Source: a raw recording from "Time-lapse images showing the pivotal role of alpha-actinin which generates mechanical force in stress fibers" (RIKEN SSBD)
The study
The authors use shRNA to knock down all four isoforms of the actin crosslinker alpha-actinin in mouse C2C12 myoblasts and compare these cells with cells expressing a non-targeting shRNA. The collection holds confocal time-lapse of stress fibers, FRAP of GFP-actin on a stress fiber, and phase-contrast migration movies.

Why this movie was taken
It is one of several control recordings (non-targeting shRNA) made for comparison with knockdown cells. A live C2C12 myoblast on a fibronectin-coated dish is filmed 3-8 h after seeding, at 37 C and 5% CO2. Green is myosin IIA-GFP; magenta is LifeAct-mCherry, which labels filamentous actin including stress fibers; overlap looks white. It is one laser-scanning confocal plane, 21 frames 30 s apart, 0 to 10 min, in a field 108 µm wide (0.113 µm per pixel). No stimulus or drug is recorded. Each channel has its own fixed contrast, so colour balance does not give relative protein amounts. There is no drift or bleaching correction, so any gradual overall dimming or colour shift would probably be photobleaching.

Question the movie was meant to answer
In a control cell, how are myosin IIA and actin arranged in stress fibers, and how, if at all, do they move or change over 10 min?

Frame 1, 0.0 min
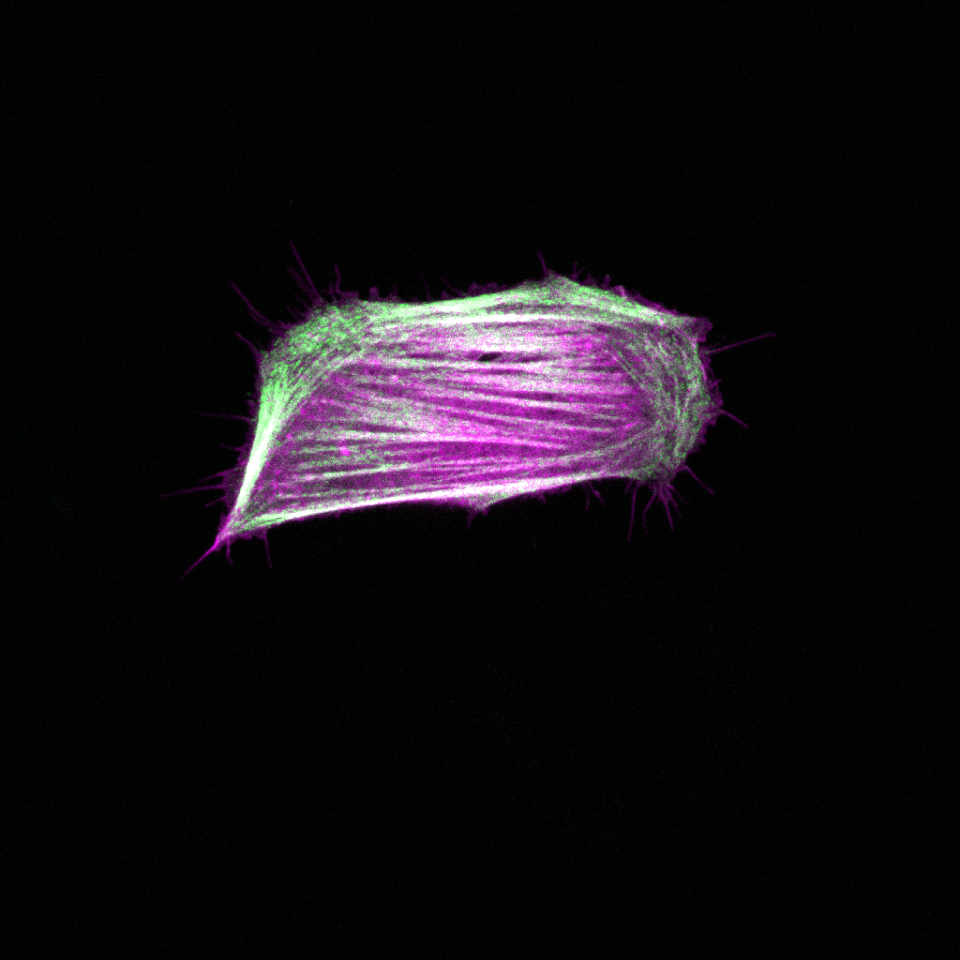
This C2C12 myoblast, which has spread on fibronectin, is held in shape by contractile stress fibers: actin bundles pulled together by bipolar myosin IIA filaments, crosslinked by alpha-actinin and usually anchored at focal adhesions. In other non-muscle cells, myosin and alpha-actinin often alternate along a fiber, so the crosslinkers help keep actin filaments in register while myosin generates tension. This control keeps its alpha-actinin, so it shows how stable or mobile myosin and actin are before the crosslinker is removed.

The cell is already polarized and probably under tension. Long, nearly parallel stress fibers run along its main axis, with LifeAct and myosin IIA overlapping on many of them. The thickest bundles follow the smooth, gently concave margins and converge on a pointed corner, as expected where contractile cables pull between anchored sites. At the two broad ends, myosin IIA instead forms short clusters in a curved meshwork, perhaps arcs still being assembled into bundles. Outside this contractile network, thin filopodia or retraction fibers carry LifeAct but little detectable myosin, so they are probably not contractile. One frame cannot show whether the clusters flow or the fibers shorten, nor does it clearly resolve a sarcomere-like repeat.

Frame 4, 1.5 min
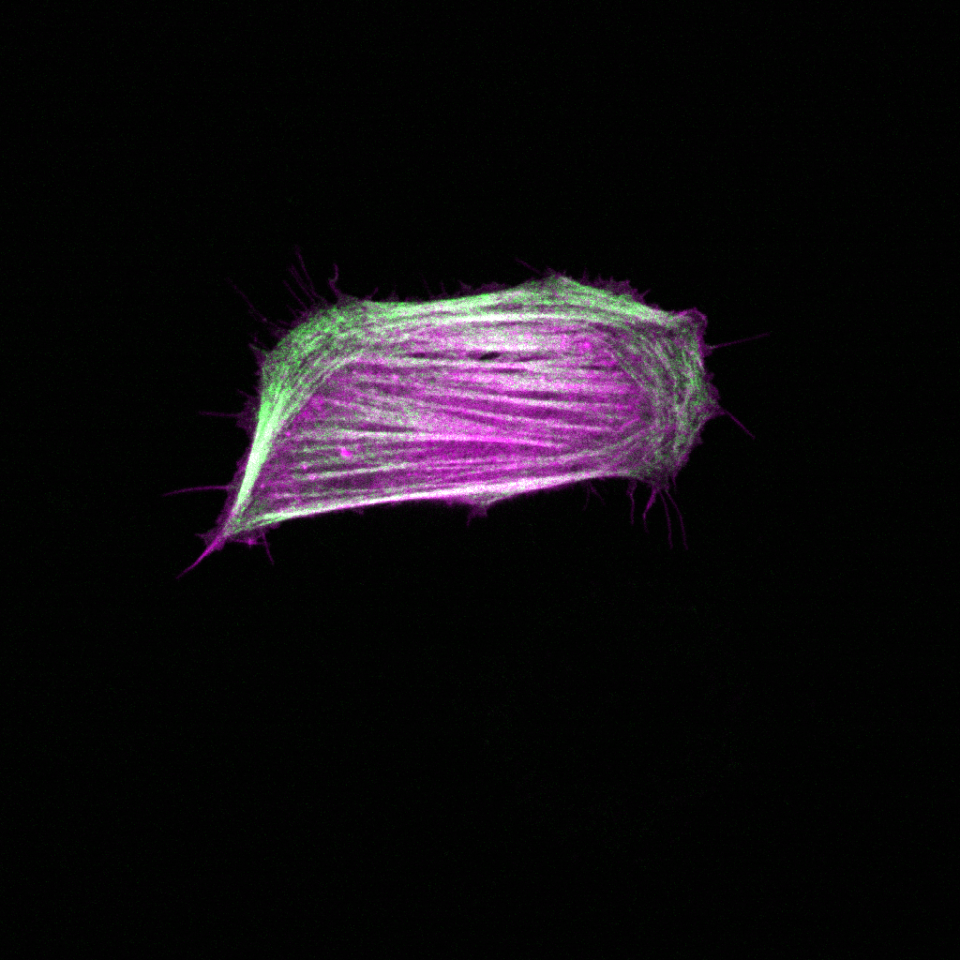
Over 1.5 minutes the myoblast keeps its contractile framework in place while actin at its edge remodels. The central stress fibers and thick marginal cables hold their course and spacing, and the pointed corner stays put. Balanced tension between firm anchors would explain this, with motors pulling without much net shortening, although individual molecules could still be exchanging within the fibers. Myosin IIA clusters in the curved meshworks rearrange slightly, but no consistent inward flow can be followed yet.

The edge is faster. Small LifeAct-rich, myosin-poor protrusions widen along the concave side and beside the pointed corner, probably driven by actin polymerization outside the contractile cables. Beside that corner, one thin process lengthens by 1.0 min and is gone by 1.5 min, while the corner's own long process and a straight one above it persist. Elsewhere one curls at its tip, and several at the opposite end swing and lengthen. This mobility favors filopodia with free tips over taut retraction fibers for the moving ones, whereas the straight process, with its still tip, could be attached.

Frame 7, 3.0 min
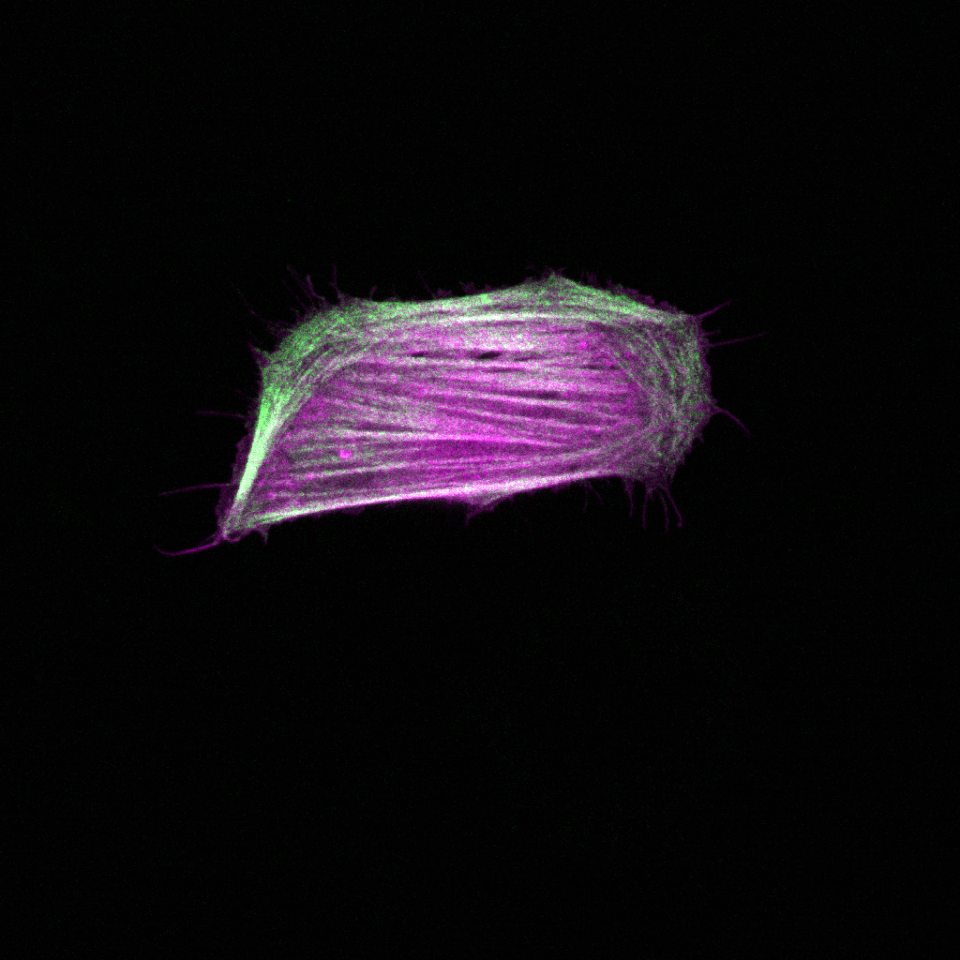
The myoblast's central stress fibers and marginal cables still keep their course, so motor pull and adhesion resistance probably remain balanced there, even if molecules turn over inside the fibers. The curved meshworks are less restrained.

At the broad end opposite the pointed corner, myosin IIA-rich strands and the LifeAct between them have moved together about 0.4 µm toward the cell centre since the start, while the marginal cables shift sideways by only about 0.1 to 0.2 µm. This looks like early retrograde flow, in which contracting arcs are drawn inward, though at 0.1 to 0.15 µm/min it is too slow to catch from one frame to the next. Strands in the shoulder above the pointed corner have moved about 0.2 µm at most.

Edge actin now partly withdraws. A LifeAct-rich lobe at the broad end's upper corner retracts as a thin process becomes prominent there, which could be a new filopodium or a retraction fiber. Several processes below shorten. At the pointed corner, the small protrusions shrink, while the long process swings outward and bends, so it is unlikely to be a taut, tip-anchored tether.

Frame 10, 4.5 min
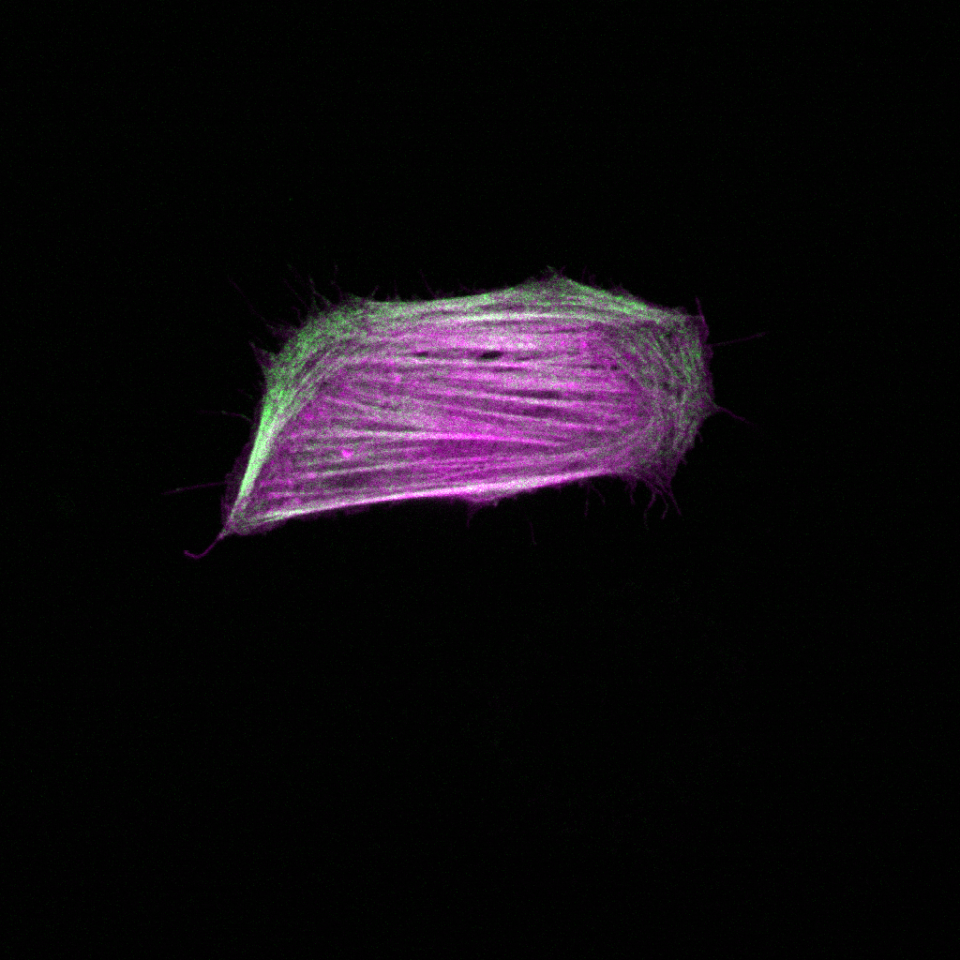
The myoblast's shoulder, above the pointed corner, now starts to draw in while the straight fibers hold. Its myosin IIA-rich margin recedes by roughly 0.5 µm between 3.0 and 4.5 min, and the myosin and LifeAct strands behind it move the same way, to about 0.5 µm from where they began. Contraction of the curved network probably drives this, since arcs in other cells also flow toward the cell centre (PMC4714978). The central fibers, the marginal cables and a LifeAct-rich spot between the bundles stay put, so tension remains balanced there. Myosin IIA-GFP has lost about a third of its signal and LifeAct about a fifth. Bleaching probably explains most of that, but not the shift of whole strands.

At the pointed corner, the long LifeAct-positive process shortens by about 3.5 µm and ends in a hook, while a small spike beside it disappears. Rearward actin flow or tip disassembly outpacing polymerization fits a free-tipped filopodium. At the opposite end's upper corner, the outward process is lost by 3.5 min, and one pointing a new way appears at 4.5 min: either a new filopodium or the old one returning to the plane. Its neighbour keeps its direction and its tip position, so it may be attached.

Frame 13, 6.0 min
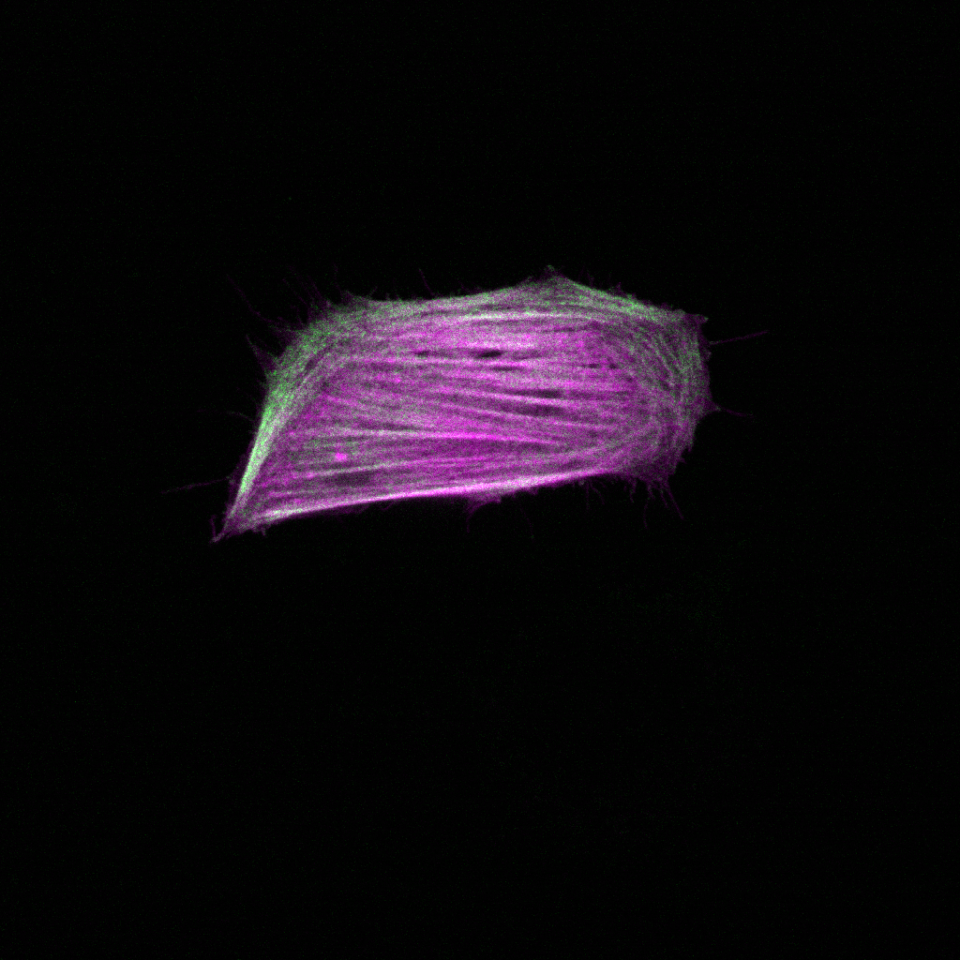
The myoblast keeps its straight, tension-bearing fibers in place while both curved ends draw slowly toward the centre. Myosin IIA and LifeAct strands at the shoulder and at the opposite broad end have each moved about 0.6 µm inward since the start. Because the two ends move toward each other, whole-cell drift cannot explain it, and contraction of the arc networks is the likeliest cause. In the shoulder, dark slits between curved strands sharpen slightly, perhaps as meshwork gathers into bundles, as arcs fuse during inward flow in other cells (PMC4714978).

The large LifeAct-rich spot, which had barely moved, now creeps about 0.8 µm toward the pointed corner while a smaller spot and the adjacent fibers stay nearly put. Lacking obvious myosin IIA, it may be an actin-coated vesicle or patch, but its identity is unknown.

At the pointed corner, the hooked process shortens gradually until 5.5 min, then collapses to a short, folded stub by 6.0 min, supporting a free-tipped filopodium. At the opposite upper corner, the newly visible process tilts outward and shrinks to a nub, while its neighbour stays extended with its tip in place, consistent with an attached tip.

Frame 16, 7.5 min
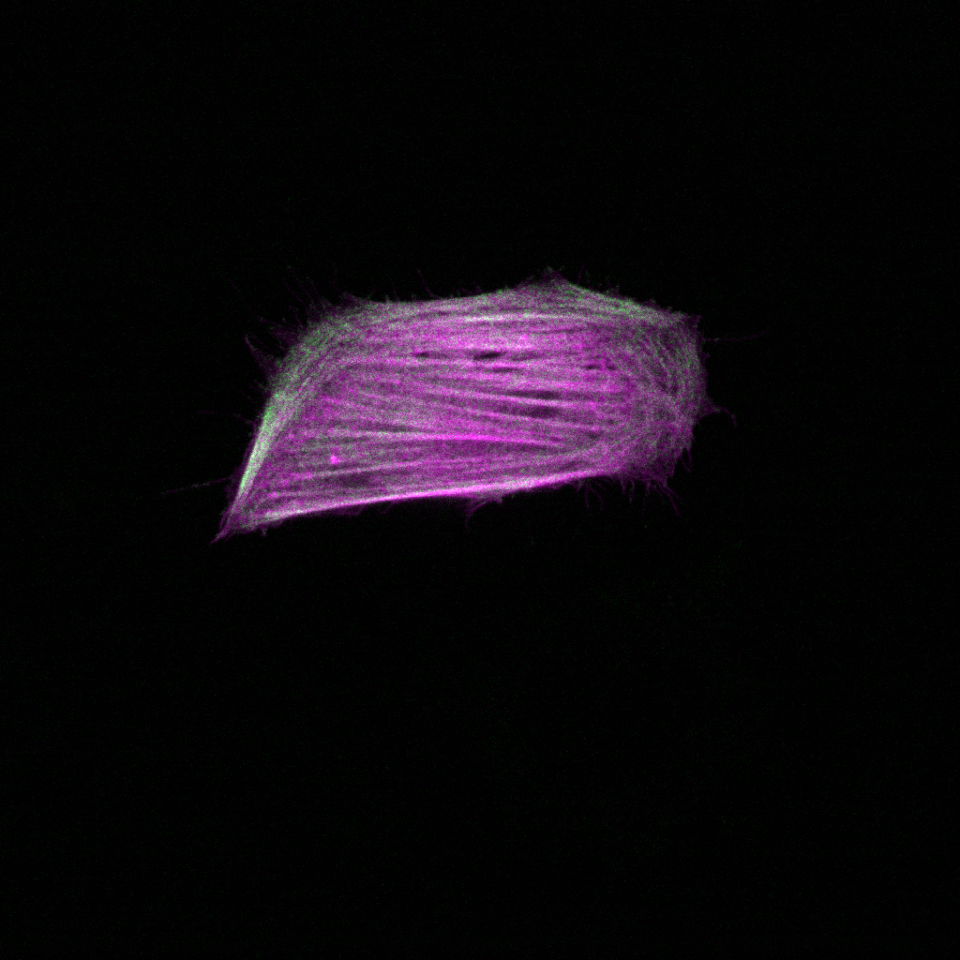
The myoblast draws both curved ends further inward while its central fibers and marginal cables keep their course. The shoulder margin recedes another half micrometre or so in 1.5 min, and its internal strands have now moved about 0.9 µm, so the margin travels farther than the strands behind it and the myosin-rich band is compacting, as a contracting network would. At the opposite end the upper corner withdraws about 0.5 µm. Its neighbouring process keeps its tip in place while its base shifts with the retreating edge, so it is probably an attached retraction fiber, now fading. A process lower on that end shortens and hooks, again suggesting a free filopodium. At the pointed corner the last side stub disappears, whereas the long, straight process above it barely moves and may be anchored.

The large LifeAct-rich spot creeps another 0.8 µm toward the pointed corner (about 0.5 µm/min) and becomes more compact, while the smaller spot and adjacent fibers stay nearly fixed. That fits an independently transported or actin-propelled patch or vesicle.

The shoulder's dark slits thin and blur, so bundling there is not clearly sustained. Myosin IIA-GFP dims more at this margin than in the cell centre, so bleaching is probably joined by inward displacement.

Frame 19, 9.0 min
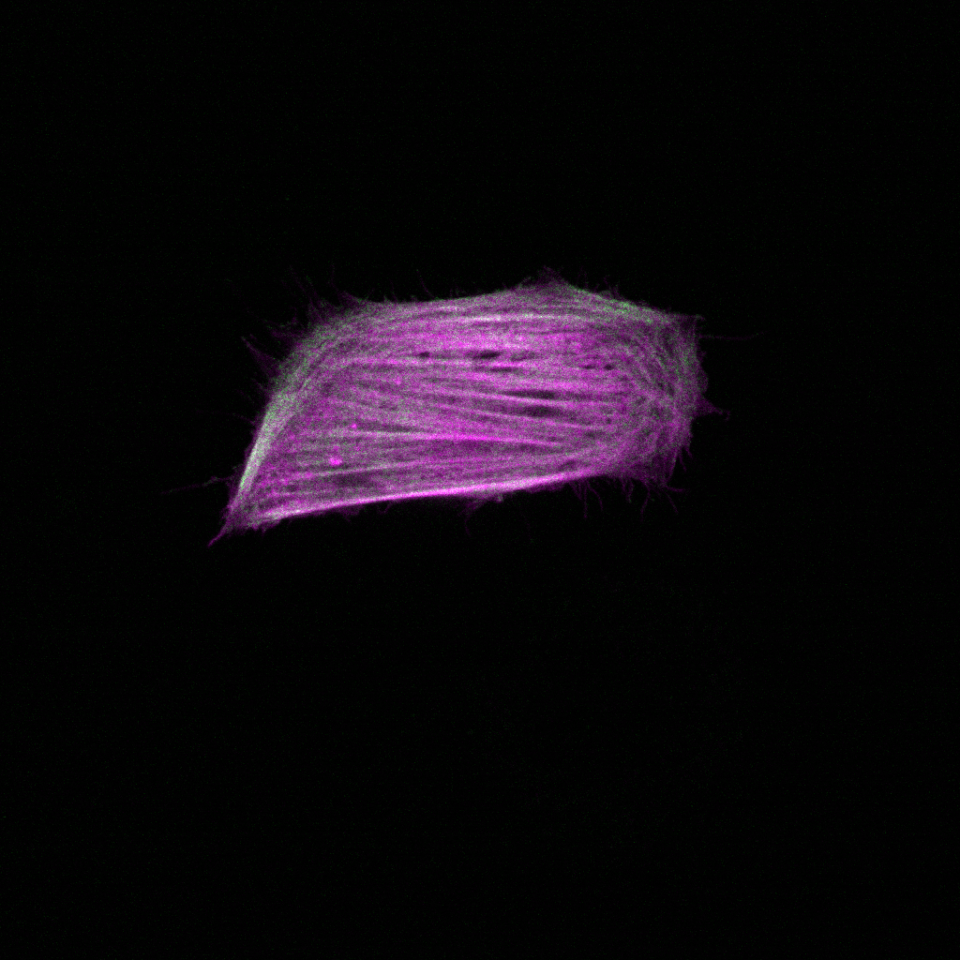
The myoblast's contractile framework still splits into two behaviours: the central bundles and straight marginal cables keep almost the same layout, fitting adhesion-supported tension, while both curved ends continue to close in. Strands at the shoulder and at the opposite end are now each about 1.1 µm inward of where they began. Outside the receding shoulder margin, LifeAct-positive spikes keep their tips in place and thin webs stretch between some of them, as retraction fibers do when a contracting edge leaves attached tips behind. Myosin IIA-GFP dims across most of the cell, mainly by bleaching, yet it rises in a myosin-poor strip just inside the opposite end's arcs. Bleaching cannot do that, so myosin has probably been carried or recruited inward, unless focus has shifted.

The large LifeAct-rich spot pauses, moving no more than about 0.3 µm, and broadens. Its creep was therefore a temporary run, as a patch or vesicle that binds and releases its transport or propulsion system might show. A smaller spot appears nearer the cell centre by 8.5 min, from new actin assembly or entry into the plane.

The tip of the pointed corner lengthens by about 0.5 µm by 8.0 min, then holds. At the opposite end, the hooked process shortens further by 9.0 min, again favouring a free-tipped filopodium.

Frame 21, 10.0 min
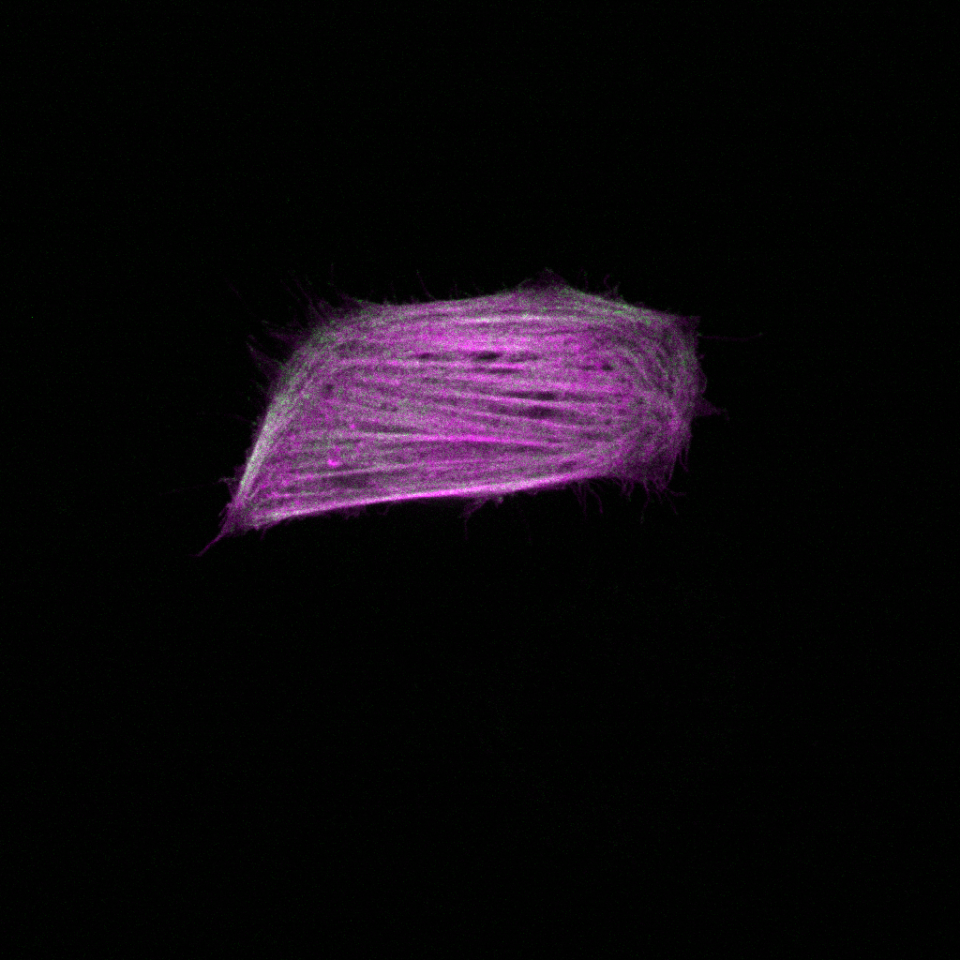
The myoblast ends the movie with its straight fibers in place and its curved ends drawn in: the central stress fibers and marginal cables keep their layout, so myosin pull and anchorage still appear balanced there. Over 10 min this control shows actin and myosin IIA sharing stable bundles at its core, while the curved networks at both ends carry myosin and actin together about 1.3 µm toward the centre, a slow inward flow of roughly 0.13 µm/min. The shoulder margin has receded by about 1 to 2.5 µm. Molecular turnover inside the fibers cannot be judged from their shape.

Actin outside the cables stays active. The pointed corner's tip shoots out about 2 µm by 9.5 min, then thins and bends. With little myosin IIA in it, probably a burst of polymerization drives a new filopodium; the cables behind it stay put, so cell-body retraction is an unlikely cause.

The long, straight process above that corner grows fainter but its tip remains where it has been since the start, which supports an anchored tip. The large LifeAct-rich spot moves only about 0.3 µm and becomes crescent-like, perhaps actin partly coating a vesicle, while the smaller spot dims.

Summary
This spread C2C12 myoblast combines a nearly static core of straight stress fibers with curved ends that flow slowly inward and a mobile actin edge. Myosin IIA presumably tensions actin bundles that adhesions, unseen here, resist. Most central fibers and the thick marginal cables keep their lateral course from 0 to 10 min, suggesting balanced force.

The ends are not balanced. At the shoulder above the pointed corner and at the opposite broad end, myosin IIA and LifeAct strands move together about 1.3 µm toward the centre in 10 min, roughly 0.13 µm/min. The two ends move toward each other, so this is not drift. The shoulder margin starts to draw in clearly after 3.0 min and recedes by about 1 to 2.5 µm, mostly farther than the strands behind it, so the myosin-rich band compacts.

The thin, myosin-poor processes are of two kinds. At the pointed corner, one bends by 3.0 min, shortens and collapses to a stub by 6.0 min, and a new extension appears between 9.0 and 9.5 min, as free-tipped filopodia would. Others, including the straight process above that corner, one at the opposite end and several shoulder spikes, keep their tips in place throughout and are probably attached. A LifeAct-rich spot moves almost 2 µm toward the pointed corner, mainly between 5.0 and 7.5 min, then slows. Myosin IIA-GFP falls to about half and LifeAct to about 70%, probably largely by bleaching, but the myosin loss is uneven.

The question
The movie largely answers it for this cell. At 0.0 min, myosin IIA overlaps actin along many central fibers and the thick marginal cables, and myosin-GFP is strongest at the shoulder, its marginal cable and the opposite end, where short clusters form curved meshworks. A sarcomere-like alternation is not clearly resolved. The straight fibers persist with little sideways movement, although sliding along their length is harder to exclude. The curved strands do move: myosin IIA and actin travel inward together from both ends, as transverse arcs do in other cells (PMC4714978). The motion is too slow to catch between neighbouring frames but is clear over several minutes. Shape alone cannot reveal molecular turnover, and one control cell cannot show what alpha-actinin contributes.

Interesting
1. The shoulder's myosin-rich margin recedes while LifeAct-positive spikes remain outside it with fixed tips and thin webs between some of them. Local contraction is probably leaving retraction fibers; the movement is clear, its cause is not shown. Membrane and paxillin markers could reveal attached tips, and low-dose blebbistatin should slow the withdrawal if myosin drives it.

2. Myosin IIA-GFP rises by about half in a myosin-poor strip just inside the opposite end's arcs while the cell as a whole loses half its signal. Inward transport or local recruitment of myosin would explain this, but a focus change could contribute. Photoconvertible myosin IIA would separate transport from recruitment.

3. The LifeAct-rich spot stays nearly still, creeps, pauses and looks crescent-like by 10.0 min. It could be an actin-coated vesicle that engages transport intermittently. The movement is clear but its identity is unknown. Faster imaging with endosome markers, plus Arp2/3 or microtubule inhibitors, would test this.

4. Lens-shaped dark gaps between central fibers occupy more of the LifeAct image from 3.0 min onward, and several persist to 10.0 min. Fibers may be separating around organelles or regrouping into bundles, but confidence is low because a small focus change could expose them. Z-stacks with organelle and membrane dyes would distinguish these.

